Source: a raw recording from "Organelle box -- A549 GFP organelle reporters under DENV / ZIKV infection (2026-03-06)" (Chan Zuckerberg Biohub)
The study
Live human lung adenocarcinoma A549 cells, each well carrying one of six GFP-tagged organelle markers, were imaged every 6 h on a spinning-disk confocal in two uninfected wells, one dengue-infected and one Zika-infected well per marker.

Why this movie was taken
It is one field of a systematic collection made to follow organelles under infection; it was not chosen for what it shows and may be uneventful. It comes from dengue well C6 (9 fields with this marker). Left panel: GFP-PEX3, a peroxisome marker, as a maximum projection that may not span the whole cell depth, shown with gamma 0.7; the brightest parts can saturate. Right panel: label-free phase of the same field, one plane. Scale 0.353 µm per pixel. Only 4 frames, at 0, 6, 12 and 18 h after the first frame; filming began a few hours after virus was added, and the exact delay and dose are not given. No channel shows which cells are infected. Cells can move, divide or detach unseen between frames. Bleaching, drift and focus are uncorrected. Fields of one well may overlap and are not independent replicates. Contrast is fixed across the companion dengue, Zika and uninfected movies.

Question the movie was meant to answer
In a dengue-exposed well, do the brightness, number or arrangement of PEX3-labelled peroxisomes, or the shape and number of cells, change over 18 h, and does any change differ from that in uninfected or Zika wells?

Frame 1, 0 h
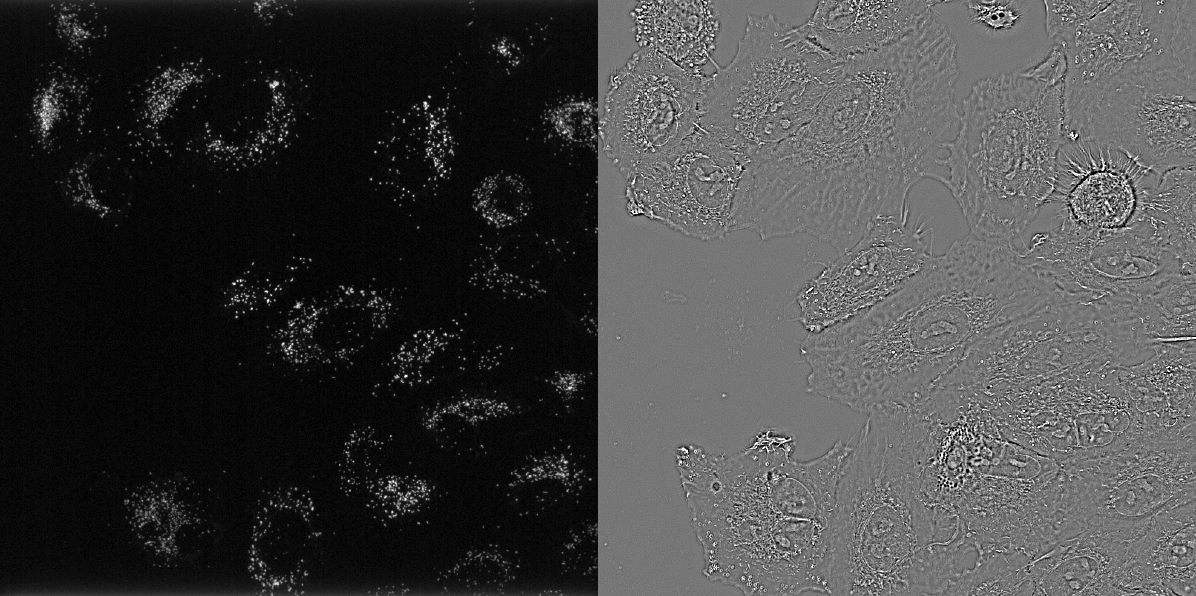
Each A549 cell, a lung adenocarcinoma cell, holds a population of peroxisomes, here marked by GFP-PEX3. PEX3 sits in the peroxisomal membrane, where it docks PEX19 carrying newly made membrane proteins, so it is needed to build and maintain these organelles. Peroxisomes break down very-long-chain fatty acids, handle hydrogen peroxide, help make ether lipids and host some of the cell's antiviral MAVS. Dengue replicates on remodelled ER membranes. In other work flavivirus infection or capsid protein alone reduced peroxisome numbers; capsid binds PEX19, but a Zika capsid altered to abolish that binding still caused the loss, so the mechanism is unsettled [PMC8874546]. The experiment asks whether such a loss, or a rearrangement, develops here.

At this point the peroxisomes look abundant and mostly separate: fine puncta form crescents or rings around unlabelled nuclei, with few in the thin outer lamellae. This probably reflects microtubule-based positioning near the cell centre. Cells differ in density and brightness, and a few bright spots may be clustered or overlapping organelles. Most cells are flat and well attached, some bordering open substrate. A large cell at that edge already contains several nuclei or nuclear lobes, and its peroxisomes are dim. One cell is rounded, with radiating retraction fibres and a ring of peroxisomes; it could be entering mitosis or detaching. Another has dense, vesicle-like contents near its nucleus, possibly stress. None of these features identifies infection, and virus was already present, so this is not an uninfected baseline.

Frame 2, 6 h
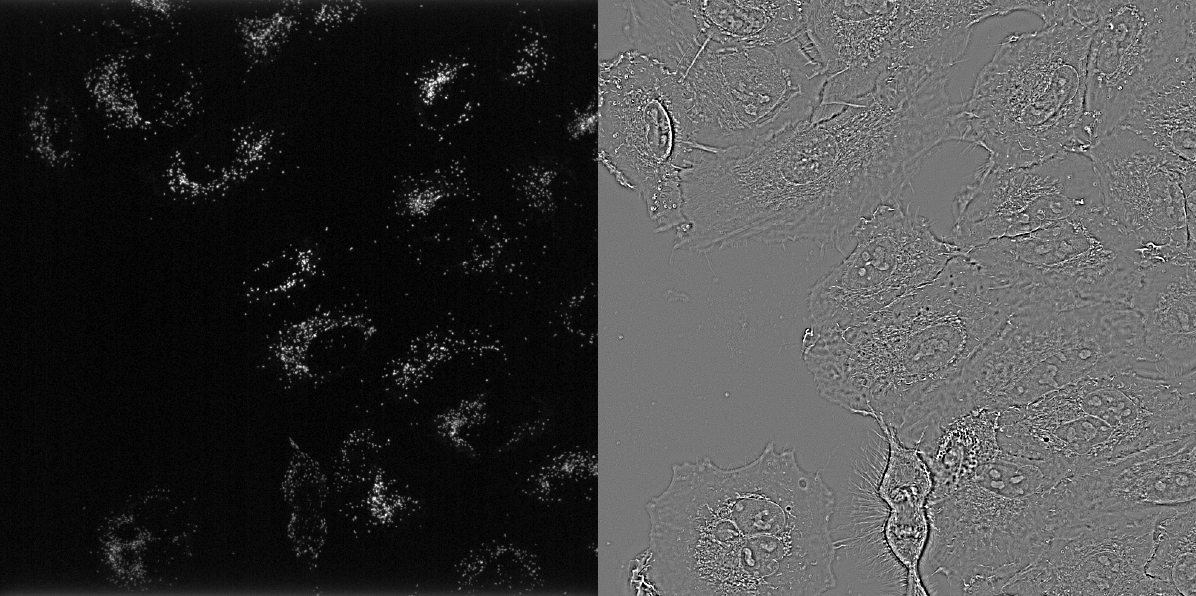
The peroxisome population persists while the cells keep moving and one divides: 6 h on, GFP-PEX3 still marks many separate puncta, with no collapse into clumps. About a tenth fewer can be resolved across the field, a small change that focus or overlap could produce. Within cells the organelles have been redistributed. In one cell at the sheet's free edge, a loose patch now outlines the nucleus, while its neighbour keeps a crescent, denser on one side. Microtubule transport and nuclear movement probably cause this; infection isn't needed to explain it.

At the lower edge, a cell that earlier held a ring of peroxisomes has drawn into two lobes joined by a narrow waist, with retraction fibres still gripping the substrate. Each lobe contains a compact bar that looks like a separated chromosome mass, so this is very probably cytokinesis, and the fine, dim peroxisomes in both lobes are passing to both daughters. The organelles remain individual puncta spread through the cytoplasm of each half, which favours a roughly even split. The earlier rounded cell is no longer recognisable; flat cells occupy its area, fitting division and respreading, but detachment isn't excluded. The vesicle-rich cell remains attached, so its suspected stress hasn't become visible death.

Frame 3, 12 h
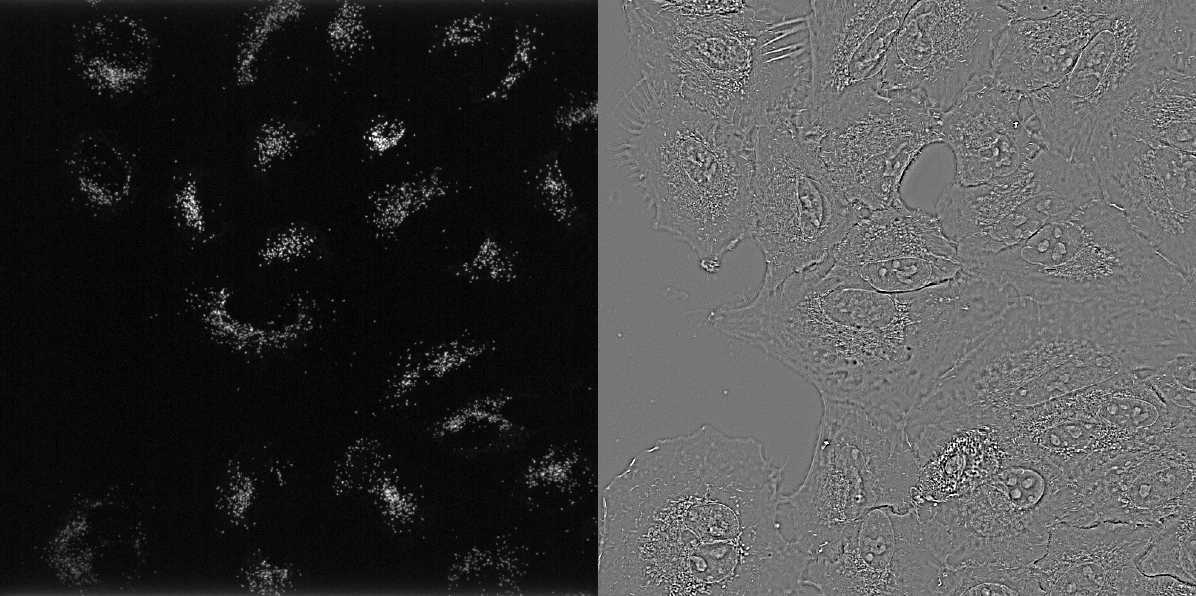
The sheet is closing over open substrate, and the two-lobed cell probably completed division. In its place are two flat, separate cells, each with one nucleus and its own perinuclear patch of GFP-PEX3 puncta. This strengthens the cytokinesis reading and suggests that both daughters received peroxisomes, although the 6 h gap prevents certain tracing. Elsewhere lamellae have spread, cutting the bare substrate from about 16% to 11% of the field, and the gap between the upper cells has narrowed to a small hole.

Peroxisomes remain punctate in every visibly labelled cell, but their populations are drawing together. In several upper and central cells they now form tighter juxtanuclear patches, including one compact, bright, curved cluster. The typical distance of a punctum from the middle of its population has fallen from about 8.7 to 7.5 µm since 6 h, while GFP-PEX3 signal per population has barely changed, so this is gathering rather than clear loss. Dynein-driven transport toward the centrosome, narrowing of the cells or an infection effect could explain it. The edge cell, if correctly followed, has its crescent on a different side of the nucleus and the same total signal as before. The large, apparently multinucleate cell and the vesicle-rich cell remain attached, with no clear sign of widespread cell death.

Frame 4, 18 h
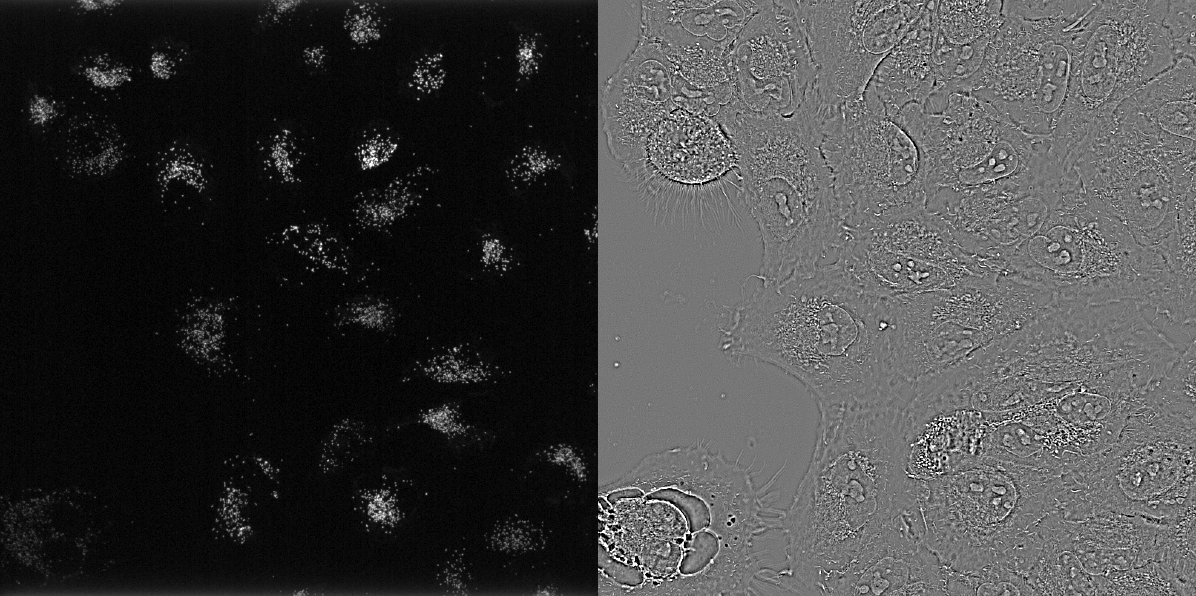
The cells are multiplying faster than they replenish their peroxisomes, and one cell has become severely stressed. Labelled populations rose from about 25 to 32 in 6 h, yet the field's total GFP-PEX3 hardly changed, so signal per population fell by about a fifth and resolved puncta per population by nearly a third. Tighter packing hides some puncta, so the second fall is an upper limit. The large, multinucleate cell now holds huge vacuoles around its nuclear region, and its puncta, already dim, are fainter again. Swollen endosomes, macropinosomes or ER could each produce this. Zika causes ER-derived vacuoles in other cells [PMC6971992], and similarly vacuolated cells appear in a Zika field at this time but in none of three uninfected fields viewed. That makes a viral cause plausible, but one abnormal giant cell cannot establish it.

The central edge cell probably divided: its broad peroxisome arc has given way to two fine, dim patches, each in its own flat cell. Together they carry the signal the arc had, split about 60:40, as expected if existing organelles were shared out. Just above, a compact patch has loosened and spread, with no fewer puncta. The compact, bright population persists in its cell. Upper gaps have closed, but the left edge has withdrawn, where a cell has rounded on retraction fibres, either entering mitosis or detaching.

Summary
PEX3 helps build peroxisomes by docking PEX19 with its membrane-protein cargo, and the cell then positions these organelles, mostly along microtubules. At 0 h, each visibly labelled A549 cell held many separate GFP-PEX3 puncta in perinuclear crescents, rings or patches. By 6 h the cells had moved and their peroxisomes had been redistributed. One cell had drawn into two lobes, each with a chromosome-like bar and puncta. At 12 h two flat cells occupied its place, each with a peroxisome patch, so it very probably divided and shared its organelles.

Labelled populations rose from about 25 to 32, almost all between 12 and 18 h, and the upper gaps closed. The central edge cell probably divided too, while another cell rounded at the edge. Peroxisome populations contracted steadily beside the nuclei, and each ended with fewer resolved puncta. By 18 h the giant, multinucleate cell had formed huge vacuoles and its peroxisome signal was weak. Most other cells stayed flat and attached. Division and movement explain much of this, but peroxisome content failed to keep pace with cell number here, as it did in the uninfected fields.

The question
Within the field, peroxisomes persisted as puncta, but became fewer per cell and more tightly gathered. From 0 to 18 h, resolved puncta per population fell from about 74 to 48 and GFP-PEX3 signal per population by about a quarter; the typical distance of a punctum from the middle of its population fell from about 9.5 to 6.4 µm. In three uninfected fields from two wells, puncta per population stayed the same (67–79 at both times), distances stayed at 7–8 µm, and total signal rose by 52–66% as cells multiplied. Total signal changed by only −6% here and +7% in a second dengue field overlapping this one by about a quarter, where resolved puncta also fell. Growth and crowding alone therefore do not explain the change, because the uninfected cells grew and crowded too. In the one Zika field viewed, signal was flat and puncta fell slightly, but it was nearly confluent from the start.

This fits the peroxisome loss reported with flavivirus capsid in other work [PMC8874546], but does not prove it. There is one dengue well and no label for infected cells. This field also began with wider, richer populations than the controls, tighter packing hides puncta, and cells were counted by eye.

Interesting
1. The giant cell had several nuclei or nuclear lobes from 0 h, well before its vacuoles appeared at 18 h, and its puncta dimmed at each step, by about 40% overall. Similar vacuole-ringed cells appear in the Zika field at 18 h and in none of the three uninfected fields. The vacuoles are clear; their cause is not. Dextran uptake, endosome and ER markers, and viral-antigen staining would separate macropinocytosis, ER swelling and infection.

2. The vesicle-rich cell stayed attached for 18 h, with only loose, fairly dim peroxisomes in its area. It may store lipid droplets or lamellar bodies, since A549 cells resemble alveolar type II cells, or it may be filled with lysosomes. Its persistence is fairly certain, its contents a guess. Neutral-lipid, ABCA3 and LAMP1 labelling would test this.

3. The probable daughters of the central edge cell together carry the GFP-PEX3 signal of the earlier arc, split about 60:40. Conserved total supports division with sharing of existing organelles and little new synthesis afterwards. Confidence is moderate because division fell between frames. Imaging every few minutes through the full cell depth would give counts.

